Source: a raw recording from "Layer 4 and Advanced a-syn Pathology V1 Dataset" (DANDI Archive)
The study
Alpha-synuclein preformed fibrils, which seed Lewy-like aggregates, were injected into mouse primary visual cortex (V1), and neuronal calcium was imaged there in vivo to follow activity in layer 4 (3-6 months after injection) and at an advanced stage of pathology (11-13 months, other mice).

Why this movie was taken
It is one of many recordings in the collection, a visual stimulation run (labelled DG, read as drifting gratings) 6 months after injection in a live Scnn1a-Cre:GCaMP8s mouse. Whether this mouse got fibrils or was a control is not stated, and stimulus times are not stored. Two-photon imaging of GCaMP8s, mainly in layer 4 excitatory neurons; it brightens when they fire and does not label aggregates. Left: fluorescence, fixed contrast. Right: same field, dF/F over each pixel's 30th percentile in this clip, 0% (black) to +119% (white); fine speckle is noise, embossed edges are tissue motion. Excerpt of raw frames 312-911 of 1500 (10 Hz), 4 averaged per frame: 150 frames, 0.4 s apart, 0-59.6 s. Rigidly aligned, resized and smoothed; bleaching uncorrected. Scale unknown; the picture may be rotated or mirrored. Not chosen for content, so it may be uneventful.

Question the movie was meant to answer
Which cells, if any, change in fluorescence during the run, when and where, and are any changes shared between cells?

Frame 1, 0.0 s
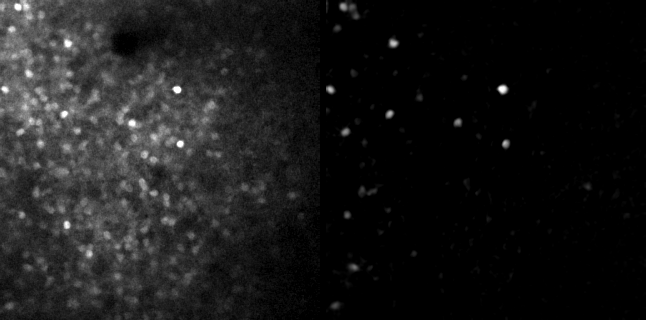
This is a population of excitatory neurons in mouse visual cortex, mainly the layer 4 cells that receive visual input from the thalamus and pass it on to other cortical neurons. When such a cell fires, voltage-gated channels admit calcium, GCaMP8s binds it and brightens, and the signal fades as calcium is pumped out and the sensor releases it. In healthy V1, a drifting grating drives mainly the cells tuned to its orientation, so only part of the population should respond to each one. The run asks which cells respond and whether they do so together; the wider study asks whether seeded alpha-synuclein aggregates alter this, though this animal's treatment is unknown.

At this moment activity is sparse and scattered. Of the hundreds of labelled somata, roughly ten stand clearly above their own baseline in dF/F, separated by quiet neighbours, which suggests that individual cells are firing or have just fired. A bright soma in the lower part of the population shows almost no dF/F, so it probably has high resting fluorescence instead. The dark, cell-free patch is probably a blood vessel. The dim flank may reflect weaker expression or uneven illumination, so its silence is hard to interpret. Without stimulus times, these cells cannot be called visually driven.

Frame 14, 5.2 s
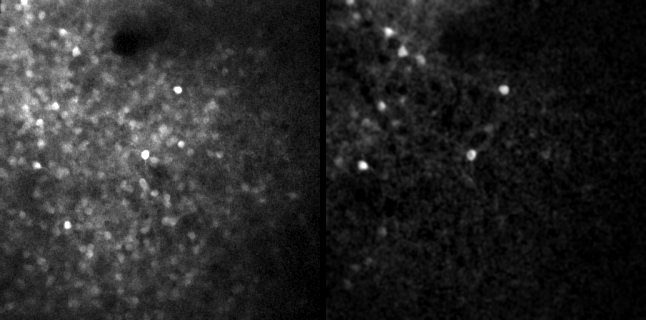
Activity passes from one sparse set of neurons to another. Most cells active at the start lose their dF/F over about two to four seconds. GCaMP8s itself decays within a fraction of a second in other work (half-decay about 0.2 s in fly neurons, PMC10060165), so this slower fade probably reflects waning firing and calcium clearance. One neuron right of the labelled centre stays bright throughout, suggesting sustained firing or persistently high calcium. Another, toward the densely labelled flank, switches on by 2.4 s with a short process lit beside its soma, and is still active at 5.2 s. A brief diffuse brightening at 0.4-0.8 s lifts the whole field by a similar fraction and switches on no clear new set of cells.

By 5.2 s several more neurons have brightened together: three clustered near the presumed vessel, one among the denser cells and one at the centre. The surrounding neuropil rises too, most strongly near that cluster, while many somata remain darker than it. This fits shared input reaching many axons and dendrites but driving only a few cells to fire. A grating or a change in arousal could cause it; out-of-focus fluorescence or slight axial motion may add to the diffuse rise.

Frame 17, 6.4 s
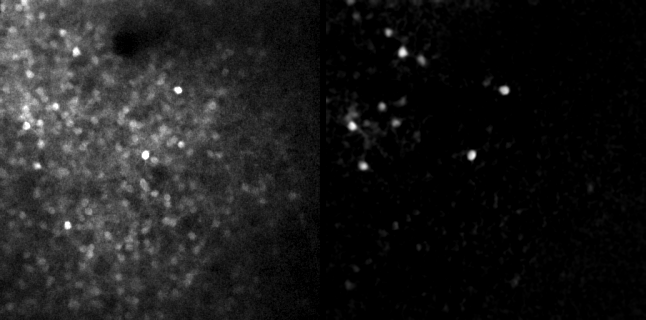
The shared rise ends quickly, while firing, or calcium left by it, outlasts it in a few neurons. The diffuse neuropil signal weakens by 5.6 s and is nearly gone at 6.0 s, yet the active somata remain bright. This fits a brief volley of input to many axons and dendrites, followed by longer spiking or slower calcium clearance in a few cell bodies. However, the fall reaches the dim, sparsely labelled flank too, about 10% of baseline there against about 15% in the dense flank and centre, so axial motion may explain part of it. Light added by a stimulus screen should change the dim areas proportionally most, and it does not.

The neurons follow separate time courses. The central cell starts as a ring at 5.2 s, probably because GCaMP8s is mostly kept out of the nucleus, then peaks near 5.6 s. Of the three near the presumed vessel, the middle one stays strong while its neighbours fade. Another neuron in the dense flank appears at 5.6 s and strengthens through 6.4 s, with faint lit processes nearby. Its late onset suggests that local recurrent input or different tuning, rather than one synchronous drive, shapes the response.

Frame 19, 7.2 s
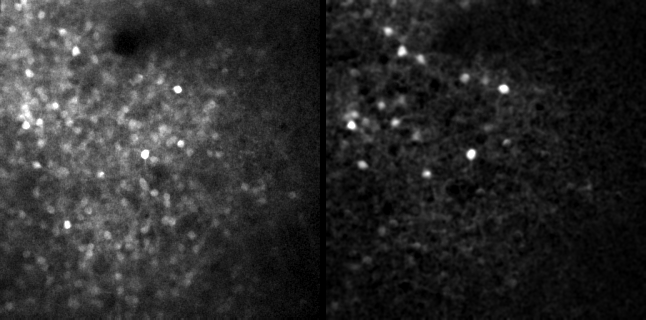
Another shared rise in activity recruits new neurons while several already active ones keep firing or re-fire. Neuropil dF/F begins to climb at 6.8 s and by 7.2 s covers most of the labelled area, about 2 s after the previous rise. Many somata stand out as dark holes in it, so again most cell bodies stay quiet while axons and dendrites around them gain calcium. The rise is about 16% in the dense flank and centre and about 10% over the presumed vessel and dim flank. That small difference fits out-of-focus neuropil shining across the field and argues against stray screen light, which should lift the dimmest areas proportionally most; axial motion remains possible.

Two neurons, one between the vessel-side cluster and the sustained neuron, the other beside the central cell, are barely visible at 6.8 s and clear at 7.2 s. The central and sustained neurons brighten again, and a thin process, probably a dendrite, lights beneath the central soma. Meanwhile a dense-flank neuron fades, so the shared drive does not move every cell together.

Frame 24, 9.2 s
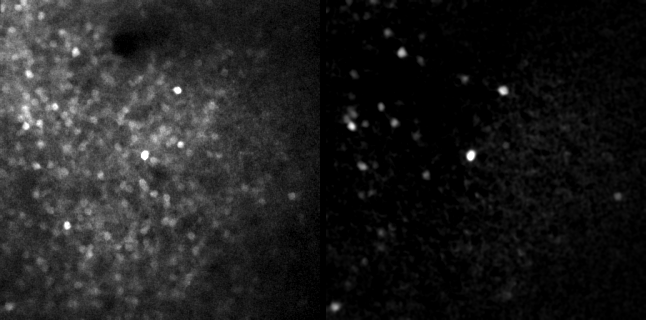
The diffuse rise dips by 7.6-8.0 s, while a few neurons hold their calcium and others join one by one. The central neuron stays near its maximum, so it has probably fired repeatedly since 5.2 s, because one brief burst should have decayed by now. The sustained neuron falls by about a third from its 7.2 s peak but remains strong. The neuron below and to the left of the central cell, and the one recruited beside it at 7.2 s, fade steadily, as expected if their firing stopped. Meanwhile a neuron at the far lower corner brightens gradually from 7.6 s, and an isolated cell in the dim flank appears at 8.4 s and peaks near 8.8 s. These staggered onsets fit separate inputs or tuning.

The diffuse rise returns at 8.4 s, as large as at 7.2 s and lifting every region by a similar 14-19%. It brings few new cells with it, so a broad brightening need not mean broad recruitment. By 9.2 s the dense flank is slightly below baseline while the dim flank is still about 8% above it. With motion texture at 8.8 s, tissue movement probably explains part of this, and it makes the earlier neuropil rises less certain as neural activity.

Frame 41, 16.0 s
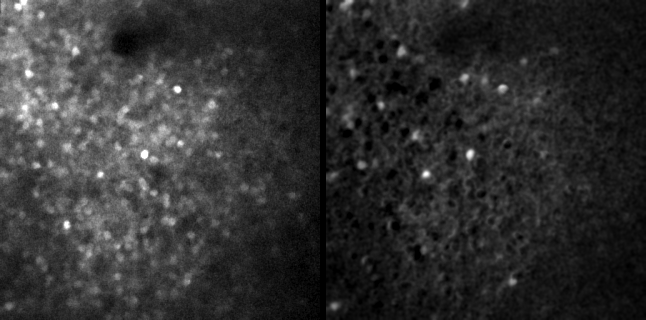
After several quieter seconds, another shared rise recruits a new set of neurons. Up to 13.6 s most of the population sits at or below baseline. The exceptions include the central and sustained neurons, a dense-flank cell that strengthens by about 10.4-12.4 s, and a neuron on the dim-flank side of the sustained cell that appears at 10.8 s and then slowly fades. The central cell weakens after 12.8 s to about half its peak by 14.4 s, then climbs again to near maximum at 15.2 s. That second climb shows renewed firing, so its raised calcium 11 s after onset is not just slow clearance.

By 14.8 s the neuron below and left of the central cell re-fires strongly, and others brighten in the dense flank and between it and the centre. Neuropil rises with them and is stronger and wider by 16.0 s, around dark, apparently quiet somata. This fits broad input exciting few cells. However, by 16.0 s the dim flank has brightened by about 24%, no less than the labelled centre, and the image has blurred, so a focus shift probably contributes. The long gap since the previous broad rises gives no sign of a regular rhythm.

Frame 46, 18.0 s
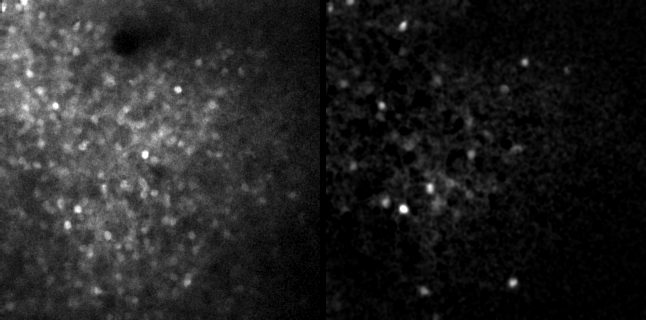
The broad rise gives way to local activity in a patch below and left of the central neuron. Diffuse dF/F weakens by 16.8 s, then at 17.2 s the neuropil in that patch brightens more than its surroundings. By 17.6 s the patch is fading, but one soma that was faintly raised at 16.4 s and clear at 17.2 s has become the brightest in the field, and two neighbours have joined it. This sequence fits input converging on nearby axons and dendrites and then driving a few cells to fire.

Meanwhile, the neuron that re-fired at 14.8 s fades almost completely, and the central cell finally declines after 16.8 s, so its firing has probably waned. A distant cell in the dense flank switches on from 17.2 s, so recruitment is not confined to the patch.

The dim flank also darkens abruptly by 17.6 s as soma outlines sharpen, so a focus shift probably contributed to the broad change, though less readily to the compact patch.

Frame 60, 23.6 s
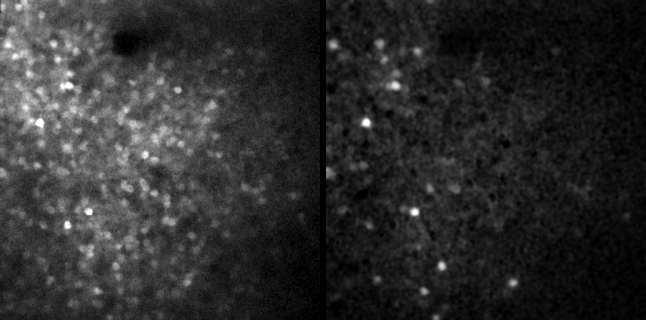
Activity moves from the patch below and left of the centre to the dense flank, with a different set of cells firing. The patch's brightest neuron holds its calcium to about 20.8 s and then fades, while a neuron right beside it appears at 21.6 s and is among the brightest by 23.6 s. Adjacent cells therefore have separate firing histories, probably through different tuning or local connections.

In the dense flank, the neuron that first switched on at 2.4 s re-fires by 18.8 s, with a lit process or neighbour beside it, and wanes over the next few seconds. By 21.6 s local neuropil rises and several somata begin to brighten. One of a close pair is strong by 22.8 s, while another keeps gaining through 23.6 s, suggesting repeated spikes. A neuron at the lower edge stays raised throughout.

Diffuse dF/F nearly vanishes at 20.0 s, then rises from 20.4 s and again at 23.6 s, when the dense flank, centre, lower population and dim flank all gain about 16%. In other work V1 neuropil fluctuates coherently over at least 200 µm (PMC5519560), so a wide shared input is plausible, but so is a focus shift. Stray light should lift the dim flank most, and it does not.

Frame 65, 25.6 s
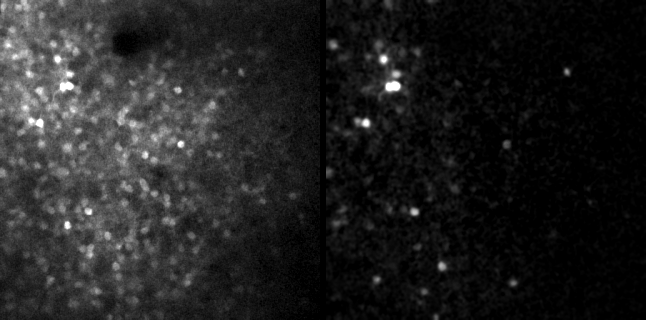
The dense flank builds into the strongest local activity so far, as neurons there keep gaining calcium while much of the population quiets. In the close pair, one neuron climbs from 24.0 s and its partner catches up by 25.2-25.6 s, with a faint curved process, probably a dendrite, lit beneath them. A neuron nearby strengthens from 24.8 s, and another appears beside the flank's already bright cell. These staggered rises fit repeated spiking under shared local or similarly tuned input, though recruitment is not only local: an isolated cell in the dim flank switches on from 24.4 s.

The patch neuron and several lower cells wane. A cell right of centre, one of those active at the start and lying below the early sustained neuron, goes from darker than its surroundings to faintly raised by 25.6 s, so it has likely resumed firing. The sustained neuron itself stays silent.

Diffuse dF/F disappears, with motion texture at 24.4-24.8 s. Because these somata rise as it falls, focus shift cannot easily explain them.

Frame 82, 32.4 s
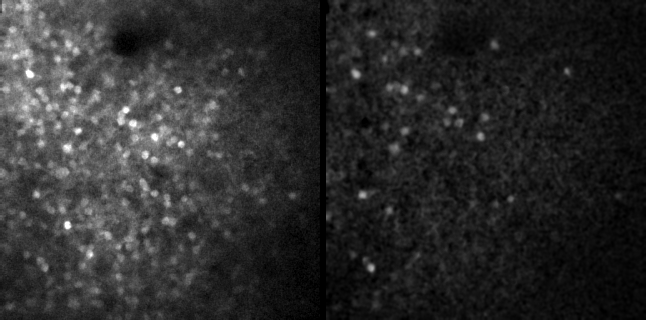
Activity leaves the dense-flank pair and passes through neighbouring cells toward the centre, ending as a weaker, more scattered response. The pair stays strong through 28.0 s, then fades by 30.0 s. A third neuron beside it is faint at 26.8 s, clear by 28.0 s and outlasts the pair, so these neighbours probably share input but fire at different times.

Nearer the centre, one neuron brightens at 28.0 s and falls back by 28.8 s. The neuron just beside it peaks at 30.0 s amid locally raised neuropil, which suggests clustered input. By 32.4 s both are modestly raised with a third neighbour. Another dense-flank cell switches on at 30.0 s and peaks near 30.4 s. The dim flank takes part through two separate cells: the one last active near 8.8 s fires again around 28.8 s, and the one that lit at 25.2 s returns at 32.4 s after fading, so it has probably re-fired.

Tissue motion dominates the diffuse texture at 28.8 s. At 32.4 s the diffuse rise lifts dense, dim and vessel areas alike by about 13-19%, so it cannot be tied to one part of the population, and a focus shift remains possible.

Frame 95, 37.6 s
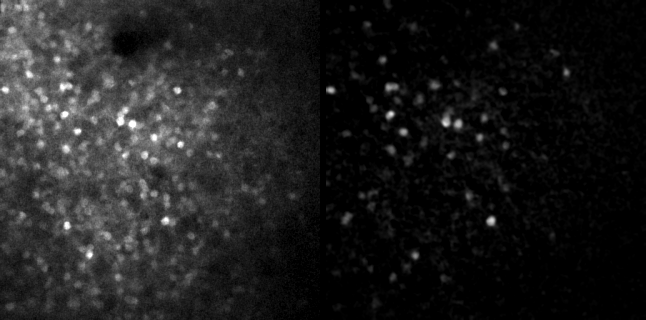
Activity flares again in the dense flank, then reaches the central group about a second later while the first cells still hold their calcium. A close pair of flank neurons brightens at 33.2 s and is intense by 34.0 s, along with two cells nearby. The central trio, weak at 33.2 s, follows: one member rises first at 34.0 s, all three are raised by 35.2 s amid brighter local neuropil, and they peak near 36.0 s. At that peak the central neuropil is up about 27%, against about 11% in the dense flank and 19% in the lower and dim areas, so shared local input probably adds to the broad rise. The delay fits spread through recurrent connections, but also a stimulus driving differently tuned cells in turn.

Two late neurons, one below the centre and one in the dense flank, climb from about 36.4 s to a peak at 37.2 s with little change in the background, so their firing is convincing. By 37.6 s they, the pair and most of the trio have dropped. Diffuse dF/F drops abruptly with them, by a similar fraction in the dense and dim areas, so a focus shift may exaggerate this decline. One trio member gains slightly against it and has probably kept firing.

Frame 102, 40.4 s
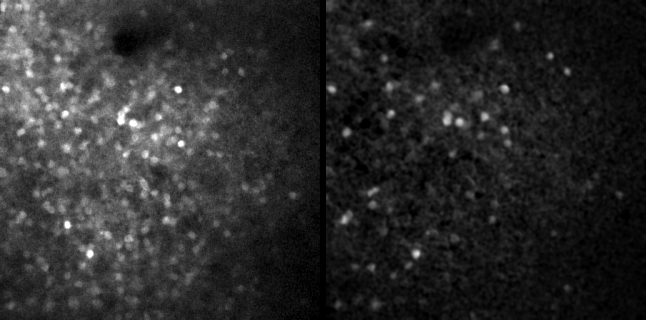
Activity moves to another set of neurons after a brief lull, with the clearest recruitment on the side of the centre facing the dim flank. Most cells active at 37.6 s weaken by 38.0-38.4 s, but two adjacent central neurons stay raised throughout, so they probably keep spiking or clear calcium slowly.

From 39.2 s a neuron on that side brightens, strengthening through 40.0 s, and two close neighbours below it join. Another cell nearer the centre catches up only at 40.0 s. Meanwhile a lower-edge neuron strengthens and one in the dim flank appears by 39.6 s. These staggered onsets fit a new stimulus or shared input reaching cells with different tuning, helped perhaps by recurrent excitation.

Diffuse dF/F also returns at 39.2 s, even in the dim flank, as the alignment shifts, so tissue movement probably contributes. The late neuron below the centre and one in the dense flank fade against that rise, which makes their waning activity convincing.

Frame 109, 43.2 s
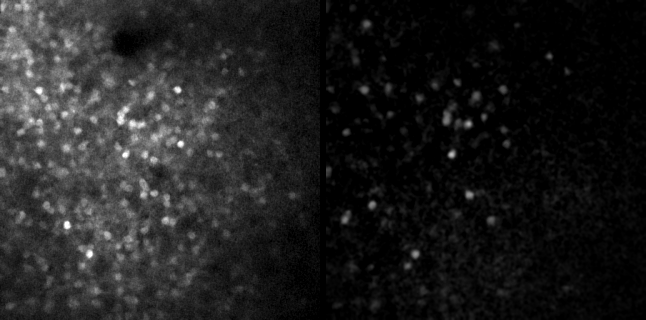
Activity broadens into another shared rise, then individual neurons fire in turn below and within the central group. Neuropil dF/F climbs at 40.8 s, most strongly from the centre toward the dim flank. By 41.2 s one neuron below the centre goes from barely raised to the brightest in the field within about 0.4 s, suggesting a burst of spikes. A short process lit above its soma at 41.6 s is probably its proximal dendrite. It then fades over about 2 s, while a lower neighbour follows a weaker course.

Between this cell and the central group, another neuron stays modest until 41.6 s, then is strong by 42.4 s. In the group itself, one member emerges from 41.2 s as the cell beside it wanes, so adjacent neurons again differ in timing, fitting different tuning or recurrent input. A dense-flank neuron also switches on by 41.2-41.6 s.

Diffuse dF/F collapses at 41.6 s by a similar 13-15% in dense, central, lower and dim areas, so focus shift may contribute. The centre, at about 28% before the drop, is still about 13% above baseline after it, so its local neuropil activity outlasts the field-wide part. The later somatic rises oppose the fall and are convincing. By 43.2 s most active cells are fading.

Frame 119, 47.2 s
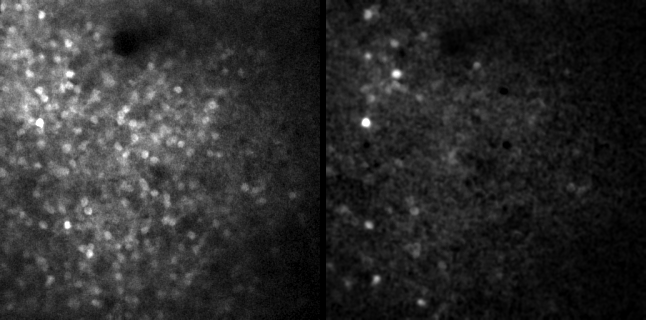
Activity shifts from the central group back to the dense flank, where several neurons start together and keep firing. The scattered central cells fade through 44.0-44.4 s. By 45.2 s, one flank neuron and another near the corner are clearly raised, and a third lies just above a weaker neighbour. The first becomes the brightest in the field by 46.0 s and stays intense to 47.2 s, while the third keeps gaining, with faint processes lit beneath it. This suggests repeated spiking under shared local or similarly tuned input. The field as a whole sits near or below baseline at 45.2-46.4 s, so no broad brightening explains it. One isolated cell in the dim flank brightens by 45.2 s, then fades.

By 47.2 s diffuse dF/F rises widely, by about 20% in the dense flank and centre and half that over the dim flank and presumed vessel, so neuropil input or focus shift may contribute. Two neurons right of the centre, raised at 43.2 s, now sit darker than their surroundings; one of them is the neuron that stayed bright for the first several seconds. Their calcium is back near its own baseline while neuropil around them rises, so they have probably stopped firing.

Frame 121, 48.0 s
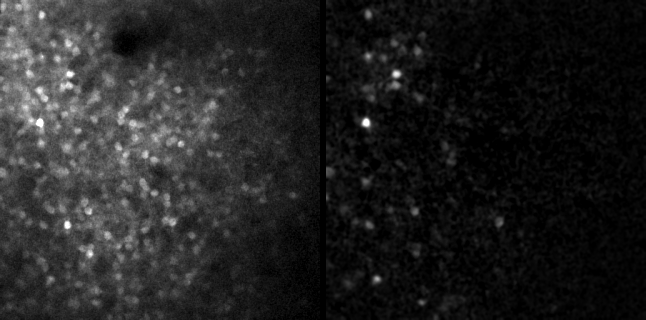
The dense flank keeps firing as the broad rise collapses, leaving a few separately active neurons. Its brightest cell stays near maximum through 48.0 s, and the other strong neuron fades only slightly, so both probably keep spiking or clear calcium slowly. The weaker neighbour directly below that second neuron strengthens into a distinct soma, and another flank cell nearer the presumed vessel appears by 47.6 s. This fits continued local input or recurrent excitation recruiting neighbours one by one.

Recruitment also reaches farther away: a neuron below the centre, toward the dim flank, emerges at 47.6 s and is clearer by 48.0 s. Its rise against the falling background makes firing convincing. The lower-edge neuron and one near the presumed vessel fade.

Diffuse dF/F drops within 0.8 s, most in the centre and least in the dim flank, which fits waning neuropil input, although focus shift may contribute. The two unusually dark cells no longer stand out because their surroundings fell, which does not show that they resumed firing.

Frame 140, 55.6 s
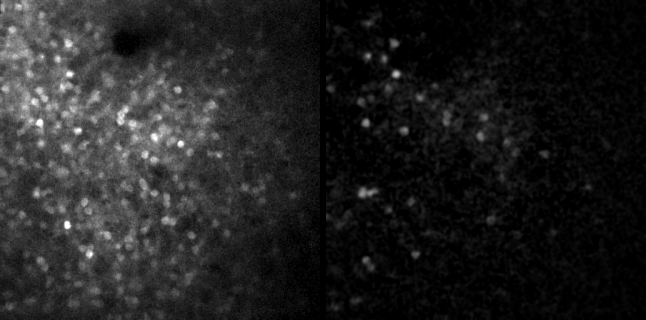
Firing in the dense flank winds down in steps, then a new set of neurons is recruited there and across the centre. The flank's brightest cell dims from 49.2 s but brightens again at 50.8 s and nearly to its maximum at 52.0 s, so it has probably re-fired before falling to a modest level by 54.4 s. Its strong companion follows a similar course and recovers again by 55.6 s. The companion's lower neighbour had faded by 50.4 s.

Diffuse rises accompany both steps, at 50.8 and 52.0 s, and the second has gone by 53.2 s. They are weaker in the dim flank than in the labelled areas, which fits neuropil input, though focus shift may contribute. Of two neurons below the centre, one lights at 50.8 s and the other only at 52.4 s; both soon fade.

By 54.4 s, several central cells and a left-edge neuron with a lit neighbour or process beside it stand out although diffuse dF/F is at its lowest, which makes their firing convincing. By 55.6 s another central neuron has joined and neuropil has brightened in a band from the flank through the centre, sparing most of the lower population. That uneven pattern fits shared local input, perhaps reinforced by recurrent excitation.

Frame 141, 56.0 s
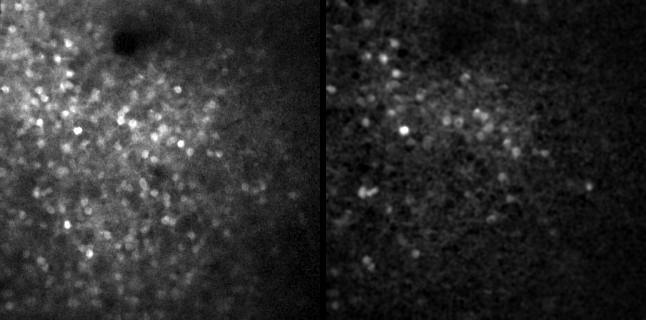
The band of activity between the dense flank and the centre intensifies within 0.4 s and recruits more neurons as the shared rise spreads. One dense-flank neuron, moderate at 55.6 s, becomes the brightest in the field, suggesting a burst of spikes. At the centre, a barely visible cell emerges as a ring, as expected for a sensor largely kept out of the nucleus, and several others appear or strengthen in a chain running toward the dim flank. Near-simultaneous onset across this band fits common input, perhaps from a visual stimulus, more than slow cell-to-cell spread.

Neuropil rises everywhere, to about 15% above baseline in the dense flank, lower population and dim flank alike, and to about 27% at the centre. The central excess is probably local input; the field-wide part could be a wider volley or a focus shift. Cells also diverge against that background: one central neuron and a flank cell that were already active do not rise with it, so their own signal has probably begun to wane. Many other somata remain dark holes, so most cells still seem quiet.

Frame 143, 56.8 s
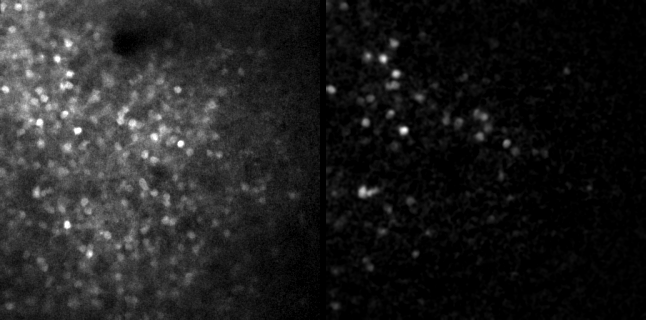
The shared rise collapses within 0.8 s, but the neurons it recruited in the dense flank largely hold their calcium. The flank's brightest cell stays near maximum through 56.4 s and dims only slightly. Two cells nearer the presumed vessel strengthen by 56.4 s, and others toward the edge of the flank become clearer by 56.8 s. The left-edge neuron and its lit neighbour or process also stay strong. Gains against a falling background make continued spiking likely in these cells.

The central chain splits up: one member toward the dim flank strengthens by 56.4 s and another just behind it by 56.8 s, while the cell at its far end and several others weaken. These neighbours probably share input but differ in tuning or in how long they fire. Lower cells and the isolated dim-flank neuron fade.

Diffuse dF/F falls most at the centre, by about 23% of baseline, but still by 11-15% in the dense, lower and dim areas. Waning neuropil input therefore cannot be separated from focus shift, and the weaker somatic declines are less certain.

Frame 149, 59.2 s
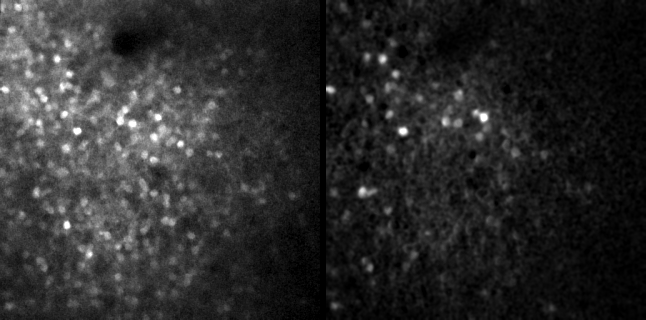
Activity persists in the dense flank while one central neuron fires anew, then another broad rise begins. That neuron, one of a close pair, is modest at 57.2 s, clearer at 57.6 s and the brightest in the field by 58.4 s. It stays intense through 59.2 s while its partner is much weaker and strengthens only at 59.2 s, fitting repeated spikes and a difference in tuning or input. Two central neighbours strengthen at 58.4-58.8 s against the falling background, so their firing is convincing. Another central neuron goes from near baseline to clearly lit within 0.4 s at 59.2 s, well above the background rise around it.

The flank's brightest cell dims by 58.8 s and recovers at 59.2 s, though the broad rise may contribute. Another flank cell and one toward the dim flank fade, while the left-edge neuron with its lit neighbour or process stays raised.

Diffuse dF/F returns within 0.4 s at 59.2 s, lifting every area and leaving the centre highest, so a focus shift may contribute but local neuropil input probably adds to it. Several somata remain dark against it, so most cells still do not join. Without stimulus times, visual drive remains unproven.

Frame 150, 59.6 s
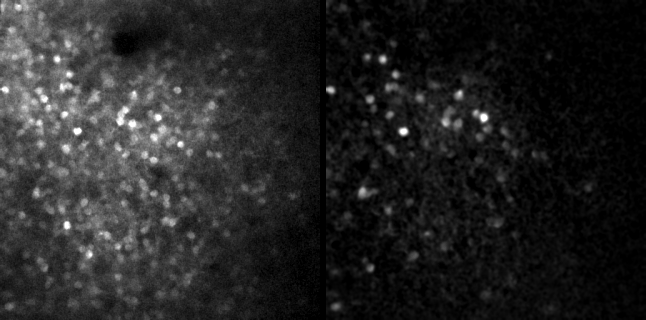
The broad rise falls by about half within 0.4 s, but the most active neurons do not follow it. The central neuron of the close pair and the dense flank's brightest cell stay near maximum, so both probably keep spiking or still hold calcium from recent firing. The central neuron that lit at 59.2 s and a flank cell strengthen modestly as diffuse dF/F falls, which makes firing plausible, while the left-edge neuron and its lit neighbour or process weaken. The dark somata stand out less mainly because their surroundings dimmed. The centre is still about 13% above baseline when the clip ends, against 3-8% elsewhere. Part of the broad rise was therefore a brief field-wide change, and the rest looks like local neuropil activity whose end is not seen.

Across the excerpt, sparse groups of neurons brighten at staggered times, sometimes sharing onsets with neighbours, and the dense flank and centre are engaged repeatedly. This fits shared input to differently tuned cells, but without stimulus times or the animal's treatment, neither visual drive nor an effect of alpha-synuclein can be inferred.

